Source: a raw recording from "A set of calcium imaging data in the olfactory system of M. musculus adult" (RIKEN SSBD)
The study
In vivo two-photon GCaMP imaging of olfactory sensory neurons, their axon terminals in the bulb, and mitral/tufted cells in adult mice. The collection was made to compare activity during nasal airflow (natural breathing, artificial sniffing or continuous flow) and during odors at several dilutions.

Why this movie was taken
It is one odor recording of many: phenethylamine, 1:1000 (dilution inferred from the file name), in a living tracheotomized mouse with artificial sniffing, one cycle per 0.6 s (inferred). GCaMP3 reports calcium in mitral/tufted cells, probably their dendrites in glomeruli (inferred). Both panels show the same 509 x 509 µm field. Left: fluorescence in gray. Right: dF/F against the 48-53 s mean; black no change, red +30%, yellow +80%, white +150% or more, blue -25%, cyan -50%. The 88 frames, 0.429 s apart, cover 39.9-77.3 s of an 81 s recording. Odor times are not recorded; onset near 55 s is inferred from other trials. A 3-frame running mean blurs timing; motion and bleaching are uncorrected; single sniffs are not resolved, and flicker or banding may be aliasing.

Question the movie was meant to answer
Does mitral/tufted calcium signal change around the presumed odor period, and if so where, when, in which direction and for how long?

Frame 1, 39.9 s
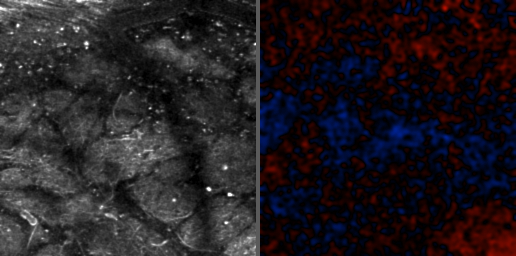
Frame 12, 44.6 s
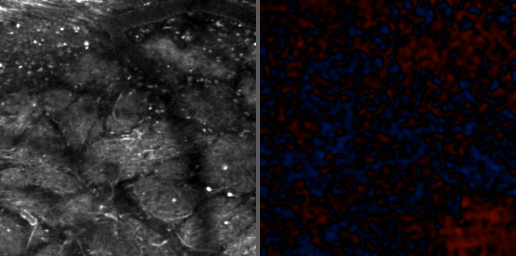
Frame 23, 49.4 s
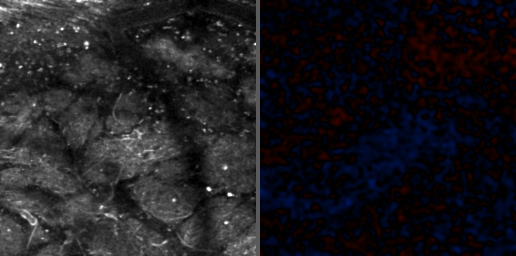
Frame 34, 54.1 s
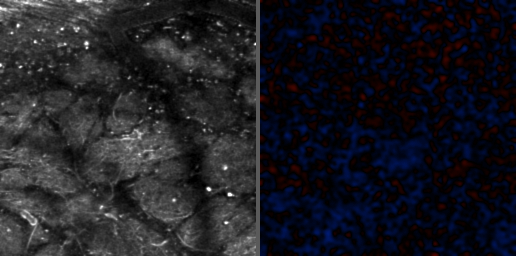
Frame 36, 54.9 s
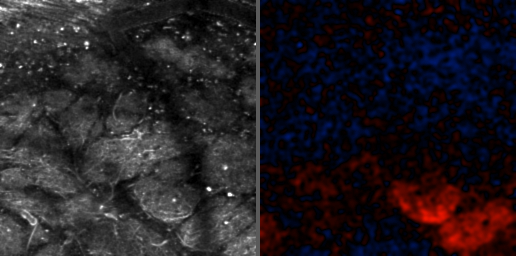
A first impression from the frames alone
Regions with the clearest sniff-linked fluctuation before odor are the ones the odor suppresses; the strongest odor responders fluctuate little. Seen: before odor the most coherent patches of rise and fall are in the central glomerulus (40.8, 47.2, 49.4, 51.5 s), the corner beyond the oval (39.9, 44.6, 47.2 s) and the elongated glomerulus. During odor the central one falls to about -14% and the extreme corner to about -30%, and my notes put their beat at about a third of its earlier size. The oval and strand-crossed glomeruli show little coherent fluctuation yet rise by 140% or more. Known: airflow alone can drive sensory neurons. Inference: airflow-driven and odor-driven channels may be partly complementary, with odor removing airflow drive in the first group, for instance by odorant antagonism at the receptor, presynaptic inhibition or postsynaptic inhibition. A caution is that suppression is visible only where resting activity is high, so part of the relation could be a floor effect.

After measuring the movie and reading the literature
Smell-silenced patches pulse with sniffs, others do too
In one field of a mouse olfactory bulb, the two patches most clearly silenced by phenethylamine already pulse with each artificial sniff and the strongest responders hardly pulse, but only about a third of the most strongly pulsing tissue is silenced, so pulsing does not predict silencing.

The tests that would decide this could not be run: other odors, airflow off, and sensory axons of the same glomeruli. The general claim also came out against its own count: of the 36 most strongly pulsing tiles, 12 are suppressed by odor, 13 unchanged and 11 excited.

The pulsing itself is real. Before odor, the central glomerulus, the corner tissue and the elongated glomerulus rise and fall every 1.5 s. A 0.6 s sniff sampled every 0.43 s should appear at 0.6595 Hz; the measured peak is 0.66 Hz. Averaging shrinks it about fivefold, so the true swing is perhaps +/-15-23% (inference). Sampling creates the slow period, but cannot make one glomerulus pulse and its neighbour stay flat. Bright puncta and registration barely pulse, and the map repeats across three trials, rho 0.90-0.92.

The reader's examples hold. The central glomerulus and the extreme corner pulse at about 4% and are suppressed by 15% and 41%. In matched windows the centre keeps 53-67% of its pulse during odor and the corner 22-41%; both recover. The oval and strand-crossed glomeruli scarcely pulse beforehand yet pulse at over 3% during odor, so the method could have seen them. More broadly, 22 of 25 tiles rising above 100% lie below the median pulse.

The counterexamples are as clear. The elongated glomerulus pulses as strongly as the central one and is not suppressed overall; its tail loses part of its pulse with no fall in mean. The glomerulus beside the corner pulses at 3% and rises 56%. Conversely, 12 of 16 suppressed tiles pulse strongly (toroidal null p=0.003), but they make only 3 of 5 separate regions, 10 of the 12 being one glomerulus. The bottom-left patch is suppressed with modest pulsing. The correlation across 15 hand-drawn regions (rho -0.66) loses significance without the two strongest responders and vanishes over the whole field.

The best reading is a one-way constraint: suppression is visible mainly where there is resting activity to lose. I put this at 0.55. It is an inference; resting fluorescence does not track pulsing. The nearest paper opened, PMC13116878, already describes basal glomerular activity that is partly airflow-driven and allows graded decreases; PMC8059884 links suppressed output to reduced glutamate input. What remains is the comparison, in one field with one odor, of sniff pulsing with odor sign.

Airflow origin and the site of suppression are untested, and the source paper was not readable. A second odor that excites the central glomerulus with unchanged pulsing would exclude fixed complementary channels.

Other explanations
1. Complementary airflow and odor channels (the reader's idea). For: ROI rho -0.66 (n=15, p=0.007); 22 of 25 tiles above +100% below median beat; tiles below row 80 rho -0.29, toroidal null 2.4%. Against: 24 of 36 top-beat tiles not suppressed; whole-field rho -0.02 to -0.07; without oval and strand rho -0.53, p=0.064; without suppressed ROIs -0.56, p=0.059. ROIs were hand-drawn after seeing the maps. About 0.15 as a general rule.
2. Chance placement of a few glomeruli. For: 5 suppressed regions, one field, one odor. Against: toroidal nulls, though these shuffle position and do not add glomeruli. About 0.25.
3. Site, receptor-level inhibition: printed precedent that suppressed M/T calcium usually goes with reduced glutamate; sensory terminals not imaged here. About 0.35.
4. Site, presynaptic, lateral or external-tufted circuit inhibition: the central glomerulus lies between strong responders, but an excited glomerulus adjoins the suppressed corner. About 0.45; the rest unresolved. (Sites 3 and 4 compete with each other, not with 1 and 2.)
5. Motion or imaging artefact: below 0.05 (puncta and registration controls).
6. Noise or brightness alone: below 0.03; repeatable map and phase.

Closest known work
Nearest, PMC13116878 (passages opened): awake mouse basal glomerular activity is stable, glomerulus-specific and partly airflow-driven, and enables graded decreases as well as increases to odor. Same: the explanation preferred here. Left as new: only the per-glomerulus comparison of sniff modulation with odor sign in one field and one odor, including strong pulsing without suppression. It cites Iwata 2017 for airflow responses in about 50% of glomeruli (OSN axons) and 80% (mitral dendrites).
PMC8059884 (passages opened): suppressed M/T calcium nearly always accompanies reduced glutamate; offers adaptation, receptor inhibition or loss of external-tufted drive. Differs: no ranking by resting sniff modulation in the passages read.
PMC7378796 (passages opened): respiration locking of OSN and mitral/tufted activity. Differs: no glomerular map against suppression in the passages read.
PMC7335155 (passages opened): antagonism between odors in OSNs, not odor against airflow drive.
PMC3027679 (abstract listing only): nasal flow shapes bulb odor responses in rat; not opened.

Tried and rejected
Tests the claim needs that could not be run: other odors, airflow off or blank, sensory-axon imaging, more fields or animals, recorded sniff times, unsmoothed data. Tests run on the second pass: threshold sensitivity, connected-region count, equal-window beat loss.
Processing: the 3-frame mean and slow sampling turn a 0.6 s rhythm into a 1.5 s one and cut it about fivefold; they cannot make one glomerulus beat and its neighbour not. They do limit amplitude, phase and beat-loss estimates in 20-frame windows. Display gamma inversion, unsubtracted detector offset and AVI rendering affect percentages. The excerpt begins at 39.9 s, so earlier odor or airflow history is unknown.
Rejected: 'beat predicts suppression' (24 of 36 top tiles not suppressed); brightness as cause (partial correlation); motion; travelling wave (scan delay). Raw pre-odor SD over 34 frames was discarded because it included odor onset. The first colour inversion was replaced. Slow pre-odor decline in the elongated and corner regions was detrended. My earlier statement that mean and beat fall together in suppressed tissue is narrowed: the elongated tail loses beat without mean loss. Last literature search refused, quota used.

